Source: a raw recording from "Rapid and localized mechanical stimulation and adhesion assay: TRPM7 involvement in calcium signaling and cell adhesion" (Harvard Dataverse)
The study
The authors vibrate the soft gel beside human umbilical vein endothelial cells (HUVECs) with a glass probe and measure intracellular calcium. One series varies the gel coating; the other compares siRNA against the ion channel TRPM7 with non-targeting siRNA.

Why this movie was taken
It is one of many single-field recordings in the siRNA series, not chosen for what it shows. The cell received TRPM7 siRNA 2 days earlier and sits on fibronectin-coated 20 kPa polyacrylamide at 37 C. Left: DIC. Right: same field, YPet/ECFP ratio of the Cameleon calcium sensor (higher = more calcium; log scale, blue <=1.5, cyan 2.0, green 2.7, yellow 3.7, red >=5). Brightness follows sensor fluorescence; colour in dim areas is unreliable. 40x widefield, pixel about 0.4 µm (inferred). 18 unevenly spaced frames, 0-514 s: every 30 s for frames 1-7 (0-180 s), about 6 s for frames 8-12 (309-334 s), then 30 s. The stimulus (about 207 Hz, probe set 6 µm from the cell edge, then lifted) fell in the unfilmed gap, 180-309 s; its exact time and the probe position are not recorded. Channels were smoothed, background-subtracted and aligned; no bleach or drift correction.

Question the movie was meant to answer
Does the calcium ratio in this cell differ before and after the vibration, and if so where and for how long?

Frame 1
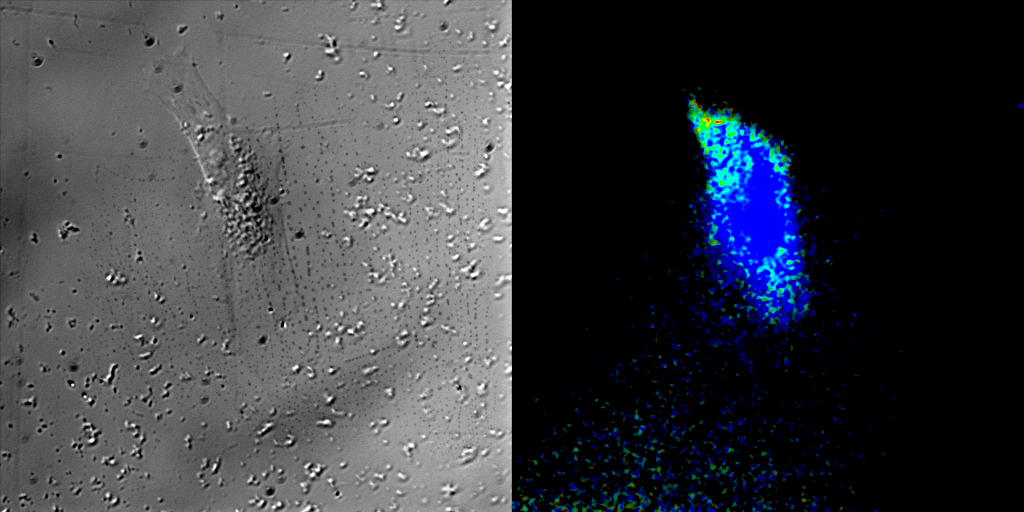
A single HUVEC adheres through integrins to fibronectin on a soft gel, so strain in the gel can reach its adhesions, cytoskeleton and membrane. Endothelial cells normally keep cytosolic calcium near 100 nM by pumping it out across the plasma membrane and into the ER, so opening a channel or releasing the stores raises it quickly. TRPM7, a calcium- and magnesium-permeable channel fused to a kinase, is one candidate route for mechanically driven entry. The siRNA should have lowered it, but this movie cannot show by how much. Cameleon reports calcium because calcium-bound calmodulin folds the sensor, increasing energy transfer from ECFP to YPet.

Before stimulation the cell appears to be at rest: its sensor-rich granular body, probably packed with organelles and vesicles, sits at a ratio of about 1.5 or less. The nucleus, a smooth oval with a nucleolus, lies beside that body toward the tapered end, and the zone over it averages about 1.8, possibly because sensor is sparser there. Higher speckle along the thin margins and tapered tip, where signal is weak, is probably noise or background error rather than local calcium entry. Each region therefore needs its own baseline; one frame cannot show whether it is steady.

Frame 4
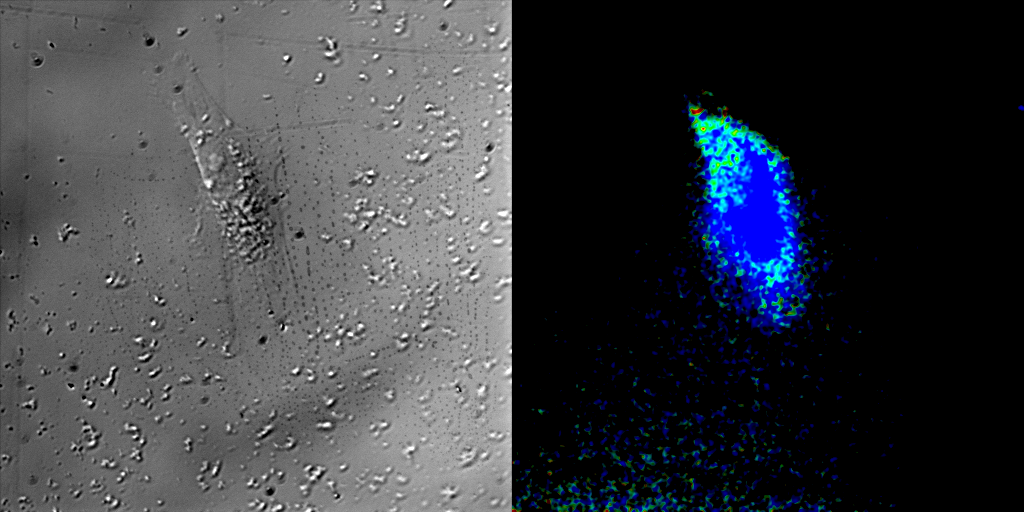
The cell holds its calcium low, with no spike or wave in the frames up to 91 s. Its sensor-rich granular body stays at or below about 1.5, which suggests that pumps and Na⁺/Ca²⁺ exchange are balancing the resting leak. Small drifts below the bottom of the scale, or spikes briefly rising and falling within a 30 s interval, would be missed.

Individual speckles along the margins rearrange between frames, as expected of noise where sensor is sparse. The zone over the nucleus persists at about 1.75-1.85, so it probably reflects a steady sensor or background bias; a standing local calcium difference cannot be excluded.

Meanwhile, the thin extension at the tapered end appears to narrow, and the nucleus and granules creep together by about half a micrometre over the gel, away from that end. Actomyosin tension and adhesion turnover could remodel and move the cell this way at resting calcium, though a focus change could contribute to the apparent narrowing. None of this tests TRPM7, because the vibration comes later.

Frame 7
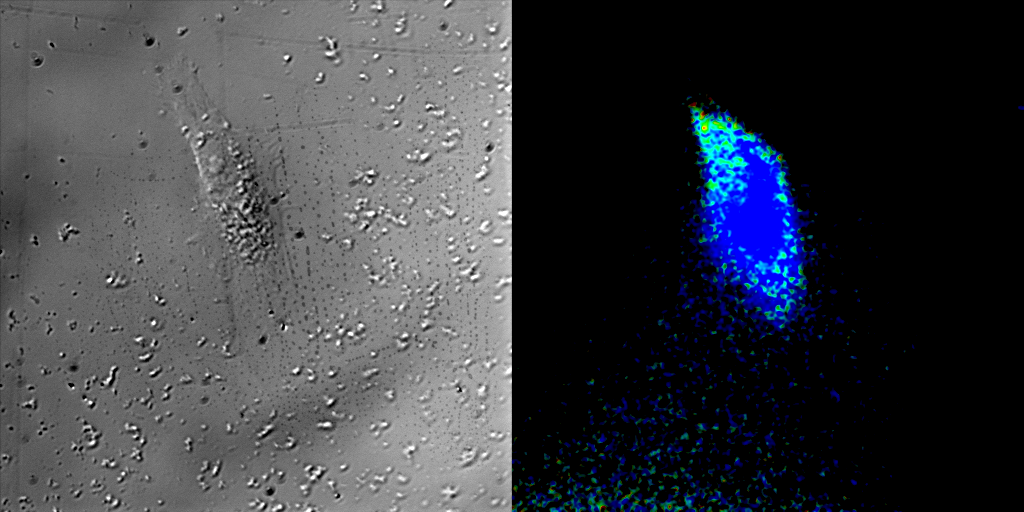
The cell completes its pre-stimulus baseline still at rest. The granular body stays at or below about 1.5 in every frame to 181 s, with no sustained rise and no wave spreading from either end. Averaged region by region, the thin cytoplasm at the far end holds at 1.64-1.69 and the zone over the nucleus at 1.75-1.87. Resting leak and calcium removal therefore seem to remain balanced, though a change confined below the scale floor, or a spike between frames, would not show.

The steady offset over the nucleus is probably a sensor effect. Cameleon without a targeting signal is often sparse in nuclei, so weak signal could bias the ratio there; cyan autofluorescence from the organelle-rich body could instead lower its neighbour. A real nuclear calcium difference is less likely, since calcium usually equilibrates through nuclear pores, as shown in neurons [PMC1950097].

The nucleus and granular body have crept together by about 1.3 µm over the gel in three minutes, away from the tapered end. That shared motion suggests slow displacement of the whole cell body rather than ordinary organelle traffic. Vibration follows, so later changes should be judged region by region against this pattern.

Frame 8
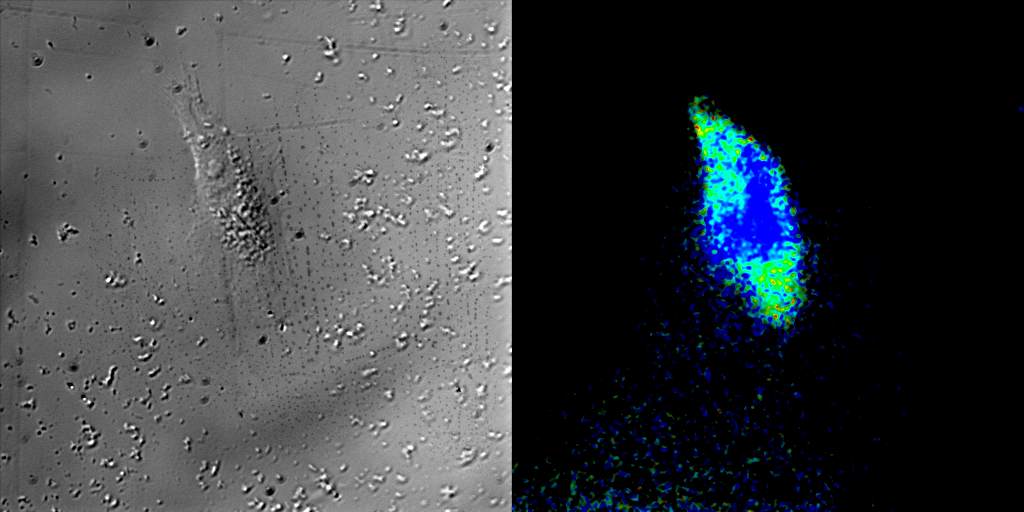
By the first frame after the vibration gap, the cell's calcium has probably risen, most at the end away from the nucleus. The frame-number label reads 212 s, but the acquisition schedule puts this frame near 309 s. In the thin cytoplasm beyond the granular body, the mean ratio has gone from about 1.65 to 2.3, with a contiguous patch at 2.7-3.7. The nuclear zone rises less, from about 1.8 to 2.0, but beyond its baseline range. The centre of the granular body stays near the scale floor, yet this low-ratio core has shrunk by about 40%, so the change reaches most of the cell.

Debris clumps resting on the gel beyond the risen end have been swept away, and only there; the probe probably touched down beside this end. In HUVECs vibrated similarly, responses needed extracellular calcium, and spread across the cell depended on phospholipase C and ER stores [PMC3203865]. Stretch-opened channels, such as residual TRPM7, TRPV4 or Piezo1, followed by ER release, are thus plausible here. Because onset was unfilmed, a spontaneous event is less likely but not excluded, and this may be the tail of a larger wave. Autofluorescence could mask the rise in the granular body.

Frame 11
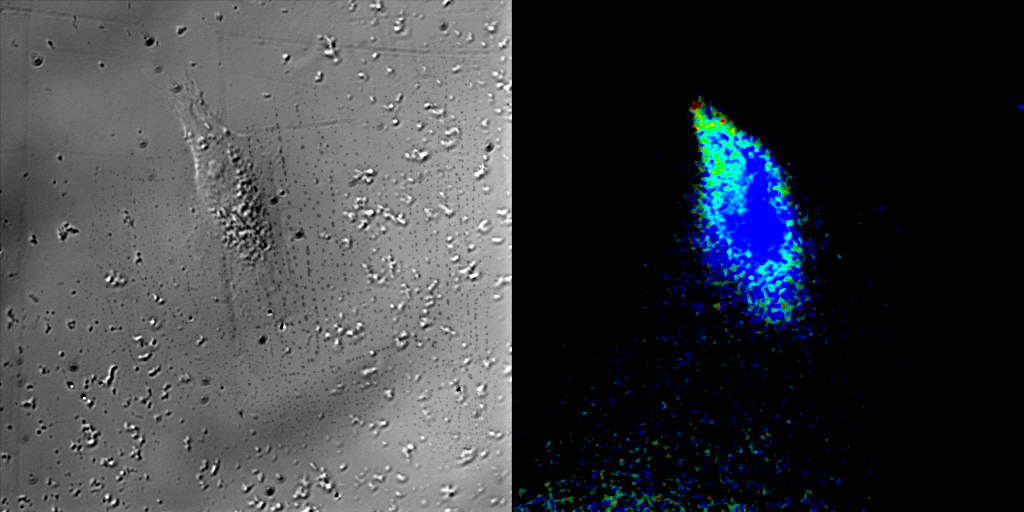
The cell is clearing its calcium rise, fastest where it was highest and more slowly elsewhere. By the acquisition schedule these four frames span only about 18 s (roughly 309-328 s), despite the labels. In the thin cytoplasm beyond the granular body, the mean ratio falls from about 2.3 to 1.9 in the first 6 s, losing about 70% of its excess, and reaches about 1.75 by 321-328 s, still just above baseline.

The rest of the cell lags. The nuclear zone holds near 2.0 throughout, and the low-ratio core of the granular body shrinks slightly further by 315 s before broadening again. The early gradient between the ends therefore flattens: calcium may be diffusing or being released toward the nucleus, or the nucleus, which lacks internal stores and pumps, may simply clear more slowly. No sharp front is seen, but the start was unfilmed, so earlier regenerative ER release cannot be excluded.

Plasma-membrane calcium pumps, Na⁺/Ca²⁺ exchange and SERCA uptake into the ER probably drive the recovery once entry or release stops. Cell outline and sharpness barely change in DIC, which argues against focus or thickness as its cause. Such rapid local recovery suggests elevation continued until shortly before filming resumed, but cannot identify TRPM7 as its route.

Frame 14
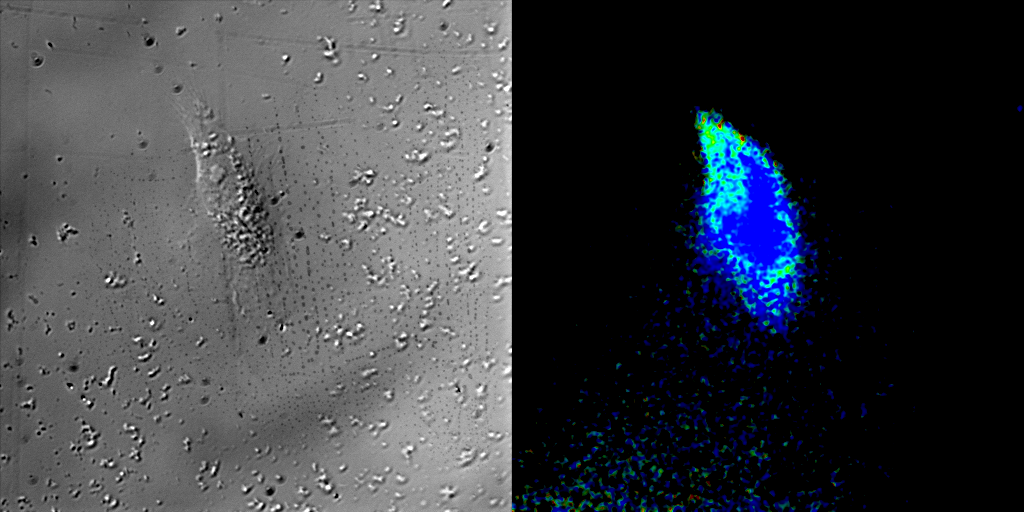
The cell finishes returning to resting calcium and stays there, with no second rise or wave in the frames to 394 s. Labels and schedule now agree, so this interval lasts about 66 s. The nuclear zone falls from about 2.0 through 1.9 at 334 s to within its pre-stimulus range by 394 s, so its recovery took tens of seconds, longer than the first fast drop at the far end. The far-end cytoplasm settles near 1.7 and the core of the granular body at or below 1.5. Extrusion and ER uptake again seem to match the leak, without the repeated spikes that ongoing IP3 signalling can produce, although 30 s sampling could miss brief ones.

The tapered end now begins to pull in: its thin extension fades and narrows in DIC, mostly after 334 s, while the nucleus advances about 1.5 µm over the gel toward the granular body. The sensor-filled margin has scarcely receded yet. Short ridges, probably membrane ruffles, appear along the margin of the opposite end. Actomyosin tension and adhesion release probably draw in the tapered end. Calcium-activated myosin light-chain kinase could contribute, but similar narrowing and creep preceded vibration, and a focus shift may exaggerate the fading.

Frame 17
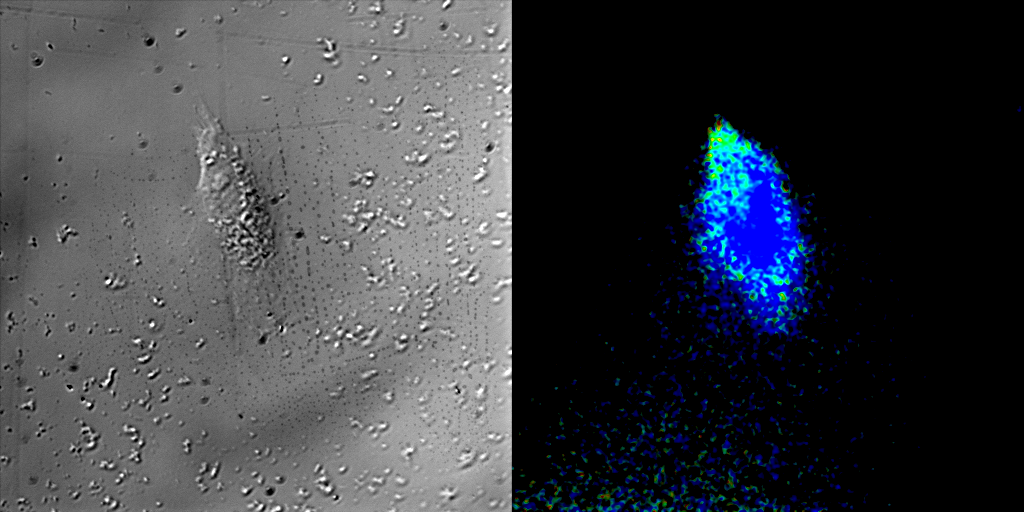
The cell keeps its calcium at rest while its tapered end pulls in, so shape change and calcium have now come apart. The core of the granular body stays at or below about 1.5, the nuclear zone within its pre-stimulus range, and the opposite end shows only speckle: a brief patch at its tip at 454 s has gone by 484 s. Pumping and leak seem balanced, with no late second response at this sampling.

The tapered extension shortens, and the sensor-filled margin there recedes by about 5 µm between 394 and 484 s. The nucleus moves about 3 µm away from that end and the granular body about 1 µm, after allowing for a small drift of the gel, so the nucleus is closing on the granules. Probably adhesions are releasing under actomyosin tension, perhaps maintained by Rho kinase, which can act without raised calcium. This weakens, without excluding, the earlier suggestion of calcium-activated myosin light-chain kinase.

The opposite end shows a faint curved rim by 484 s, and its sensor signal is stronger than at 334 s at a resting ratio, so cytoplasm may be moving into it. This resembles rear retraction in a slowly crawling cell, though any advance of that edge is at most a couple of micrometres.

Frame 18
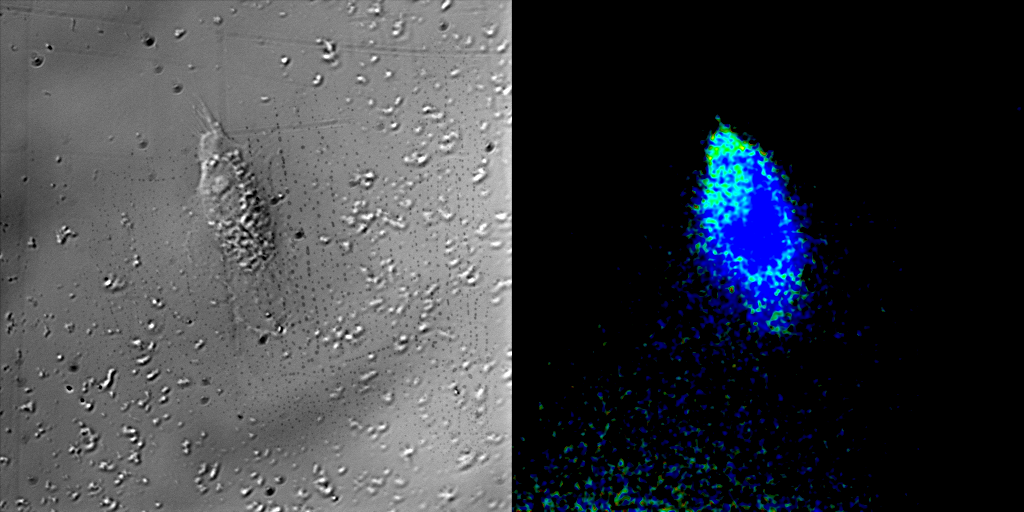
The cell ends the recording at resting calcium. The core of its granular body stays at or below about 1.5, and the nuclear zone is near 1.85, within its pre-stimulus range. A small dim patch near 2-2.7 at the opposite tip is no larger than earlier flicker. Leak and removal seem balanced, about three minutes after most of the rise cleared.

At the tapered end, the cell shows fine, straight strands beyond a rounded shoulder, and the sensor-filled tip ends in a thin thread. These are probably retraction fibres: membrane and actin still tethered to fibronectin as the cytoplasm withdraws. The sensor margin there has receded about 7 µm since 334 s, so the withdrawal is real, although a focus change helps the strands and shoulder stand out. At the opposite end a continuous curved rim now borders the thin cytoplasm, probably the ruffling edge of a lamella, so the cell looks polarised with its tapered end as the rear.

Overall, the movie supports a ratio rise after vibration that was strongest at one end, lost about 70% of its local excess within 6 s of filming resuming, and faded over tens of seconds elsewhere. Its onset and peak are unknown, and one cell cannot test TRPM7's part.

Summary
HUVECs keep cytosolic calcium low by pumping it out and into the ER; strain passed through fibronectin adhesions can open membrane channels and upset that balance. From 0 to 180 s this cell was at rest and steady in every region. At about 309 s, the first frame after the vibration gap (labelled 212 s), the thin cytoplasm at the end away from the nucleus averaged about 2.3, up from 1.65, and the rest of the cell was raised less. Debris was swept from the gel beyond that same end during the gap, so the probe probably touched down there. About 70% of the local excess was gone within 6 s, while the nuclear zone stayed near 2.0 until about 328 s and returned to its baseline range by about 394 s. No later wave was seen to 514 s. Meanwhile the nucleus and granular body moved away from the tapered end, slowly before vibration and faster after 334 s, and that end withdrew about 7 µm, probably under actomyosin tension, leaving likely retraction fibres.

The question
Yes, the ratio differs before and after. It is highest in the thin cytoplasm beyond the granular body, but the rise is cell-wide: averaged over the cell, the ratio goes from about 1.67 to 1.86 at 309 s, 1.82 at 315 s, 1.74 at 327 s and 1.70 at 364 s. The filmed tail therefore lasts seconds at the far end and tens of seconds around the nucleus; onset and peak fell in the gap. Values near 2 still cover more of the old granular area late on, but the nucleus had moved toward it by then and its own ratio was back in range, so this is probably displacement rather than lasting calcium. The matching position of the cleared debris makes vibration the likely cause, without proving it. TRPM7's part cannot be judged from one cell: a non-targeting cell from the same day also rose first at one end, then more broadly.

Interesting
First, the rise was strongest beside the cleared debris and the difference between the ends flattened within seconds. In HUVECs vibrated similarly, entry needs extracellular calcium and spread needs phospholipase C and ER stores [PMC3203865], so entry at the strained end followed by release or diffusion fits. Confidence is moderate; filming through the stimulus, with the probe at each end and with thapsigargin, would test it.

Second, the nucleus crept about 1.3 µm in the three minutes before vibration but nearly 5 µm in the last three, while the opposite end gained sensor signal and a ruffle-like rim. The cell may have been crawling already, and the calcium rise may have hastened release of its rear. I am fairly sure of the movement, not of the link; unstimulated cells, a Rho kinase inhibitor and labelled myosin would test it.

Third, the nuclear zone recovered more slowly than the far-end cytoplasm. Slow nuclear clearance, late spread of calcium or sensor bias could explain it. Confidence is low; nuclear-targeted and calcium-insensitive sensors would decide.

